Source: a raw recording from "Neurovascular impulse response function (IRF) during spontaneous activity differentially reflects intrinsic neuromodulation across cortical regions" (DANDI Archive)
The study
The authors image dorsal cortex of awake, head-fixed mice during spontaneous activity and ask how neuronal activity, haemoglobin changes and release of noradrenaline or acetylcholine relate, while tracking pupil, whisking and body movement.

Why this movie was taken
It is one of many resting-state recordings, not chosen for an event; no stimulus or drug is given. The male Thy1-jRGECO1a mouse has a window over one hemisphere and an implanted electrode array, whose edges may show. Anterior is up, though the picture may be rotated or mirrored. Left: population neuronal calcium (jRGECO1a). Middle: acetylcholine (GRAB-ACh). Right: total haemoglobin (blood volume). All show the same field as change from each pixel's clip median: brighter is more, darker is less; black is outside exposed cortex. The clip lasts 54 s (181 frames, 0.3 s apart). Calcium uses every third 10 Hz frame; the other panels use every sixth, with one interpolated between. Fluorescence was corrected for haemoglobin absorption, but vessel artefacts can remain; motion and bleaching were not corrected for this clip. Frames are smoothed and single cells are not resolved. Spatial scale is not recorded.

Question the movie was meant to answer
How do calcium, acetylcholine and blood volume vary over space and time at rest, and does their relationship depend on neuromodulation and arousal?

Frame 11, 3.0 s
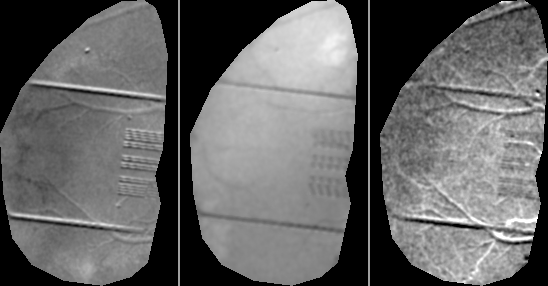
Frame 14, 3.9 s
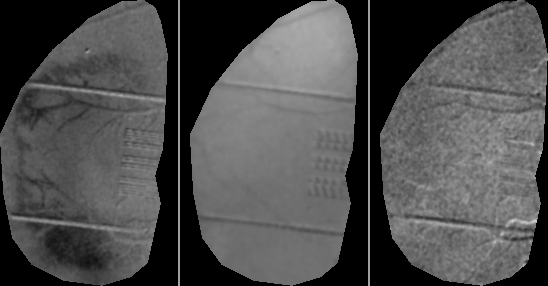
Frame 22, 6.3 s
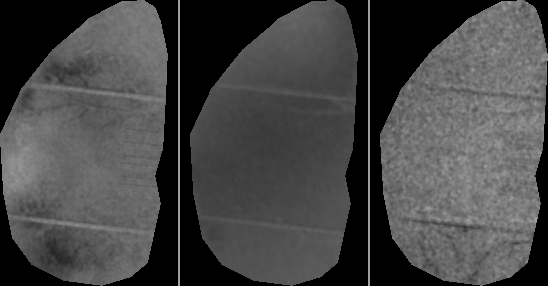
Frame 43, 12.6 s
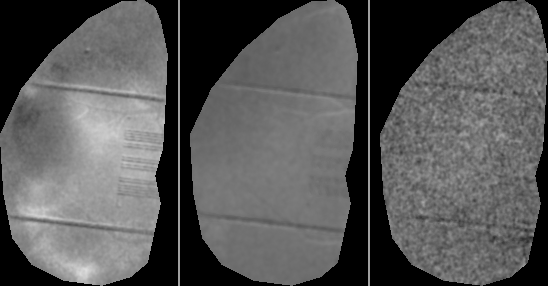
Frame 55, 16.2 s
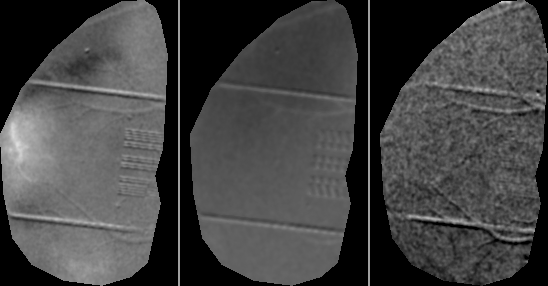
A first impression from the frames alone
A mid-lateral core and its surrounding ring swap sign between aroused and quiet periods. Seen in frames: in broad active states with near-median or raised acetylcholine, nearly the same mid-lateral patch stays dim inside a bright surround (1.5, 12.6, 17.7, 21.3, 36.6, 53.1 s). With lower acetylcholine the near-opposite map appears at 46.2 s, when the core is bright behind a dark frontolateral arc. The core is dim again by 46.8 s, with the frontolateral margin and posterolateral cortex active. Parts of the ring are also the sites of the recurrent lulls. Inference: flares and lulls may be two ends of one antagonistic network mode, biased by arousal, rather than independent local events. The core might be a somatosensory territory suppressed during movement or unused by it.

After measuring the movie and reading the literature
One lateral cortical patch brightens less during movement
When this resting mouse fidgets, most of the imaged cortex becomes more active but one side patch, perhaps whisker or face touch cortex, rises only a little; it usually goes up and down with its surroundings rather than opposing them.

The reader saw a mid-lateral patch that stays dark while its surround lights up, and once the reverse, and proposed that the two are poles of one antagonistic network switched by arousal.

The test that this needs came out against it. Without global correction, patch and ring rise and fall together (r +0.64), also without the opening bout and after high-pass filtering. None of 42 box positions gives a negative correlation. Negative maps appear only after removing the global signal, and then from every seed. Only 10 of 181 frames show clearly opposite signs, no more than a passive follower of the ring would give.

The picture itself is real. In all six named active frames the patch lies 3 to 8 frames' worth of nothing dramatic below its own median but about 3 to 4.5% dF/F below the ring; that is, it fails to rise. At 46.2 s it is spared (-0.1%) in a lull of the ring (-3.9%), and in three other lulls it goes dark as well.

What remains is graded. In 9 of 10 high-movement bins the patch is below the ring, yet in 7 of 10 it is above its own median; at 9 of 10 sudden ring rises it rises, and at 9 of 10 it rises less than the ring. The difference falls with acetylcholine (r -0.58) and movement (rho -0.70). The other recording of the same mouse agrees: 8 of 8 bins and 14 of 14 onsets. In four other mice the lateral third gained less with movement than the medial third, but the patch could not be identified there, and one mouse showed no lower correlation.

The best explanation is unequal participation of regions in one shared arousal and movement signal. It is not one fixed gain: the patch follows the ring one-for-one below the ring's zero and about a third as much above it, in both recordings, beyond a single-slope null. Wide lulls combined with movement responses that mostly spare the patch would do this; an active cap would too. Against a cap, acetylcholine barely improves held-out prediction, and the partial correlation with movement is within its null; the one with acetylcholine (-0.26) is just outside. Cause and identity of the patch are untested.

Median subtraction sets where zero lies, so it shapes the words dim and bright, but not the correlations. Residual vessel signals may inflate the ring.

The nearest opened paper, PMC5883328, reports that running hyperpolarises barrel cortex while depolarising limb sensorimotor cortex. Only the slope asymmetry, in one mouse, is left as new. The source paper was not found; its record does not mention the pattern.

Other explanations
1) One antagonistic core-ring mode biased by arousal (about 4%). For: negative maps after global removal; the 46.2 to 46.8 s reversal. Against: raw r positive at every timescale tested; all seeds go negative after global removal; the sign-mixed components PC2 and PC4 do not follow movement or whisking (p 0.44-0.86; ACh r -0.16 and 0.24).
2) Active mild suppression or capping of the core at high arousal on top of the shared rise (about 15%). For: the slope asymmetry in 2 of 2 recordings; partial r with ACh given the ring -0.26, just outside null (-0.22 to 0.19); published S1b hyperpolarisation in running (PMC5883328). Against: partial r with movement -0.36 and -0.24 lie inside their nulls; adding ACh barely changes held-out prediction of the core (R2 0.377 to 0.391; second recording 0.562 to 0.553); the core is higher in high- than low-movement bins (0.64 vs -1.01). Also, the asymmetric model improves held-out R2 only from 0.377 to 0.398 here (0.562 to 0.655 in the second recording).
3) Haemodynamic, motion or indicator artefact as the main cause (about 6%). For: vessel-shaped dark branches and moving edges in calcium; ring amplitude may be inflated along vessels. Against: the patch is broad, and core vs HbT r is 0.17. Indicator ceiling was not tested, although the patch's own flares exceed its level in movement (8.8% at 34.2 s).

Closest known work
Nearest: PMC5883328 (passages opened), widefield voltage imaging: running depolarises limb sensorimotor and auditory cortex but hyperpolarises mapped barrel cortex. Same: a lateral sensory patch responds to arousal unlike its surround. Differs: voltage, running, mapped areas, negative sign; here raw calcium still rises slightly. Left as new: only the below/above slope asymmetry with simultaneous ACh, in one mouse.
PMC10120783 (passages opened): widefield calcium in locomotion; activation differs between regions, probable barrel nodes discussed for connectivity. No ACh, no core-ring claim.
PMC10263341 (passages opened): barrel excitatory cells depolarise at whisking onset, yet only VIP cells significantly raise firing in free whisking; compatible with a weak calcium rise. Single-cell recordings.
PMC6565743 (abstract only): barrel L2/3 and L5 activity rises in running with whisking; fewer neurons respond to whisking alone.

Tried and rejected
Core box sweep, 42 positions: core-ring r 0.45 to 0.89, never negative; opposite-sign frames at most 13 per direction of 181. Dropping the first 4 s; high-pass at 1.5, 3, 6 s. Global removal by regression and subtraction, core excluded from the global; ACh regression; six seeds. PCA. Circular-shift and phase-randomised surrogates. Ring split: core minus each of four ring parts falls with movement (rho -0.53 to -0.71), but in the second recording the frontolateral part hardly differs from the core (-0.18), so a closed ring is not upheld there. Clipping 0.22% at each end.
Not possible: atlas or sensory mapping, full 10 Hz movement/whisking (only 27 autocorrelated 2 s means per movie). NMF not run. Core and ring boxes were chosen after seeing this movie; rec_16137788 is their only unseen test.
Processing: the clip median sets each pixel's zero, so 'dim' and 'bright' and the slope break depend on it, but it cannot change correlations. Smoothing blurs borders; interpolation and the slow sensor limit ACh timing; the 54 s excerpt holds few bouts.

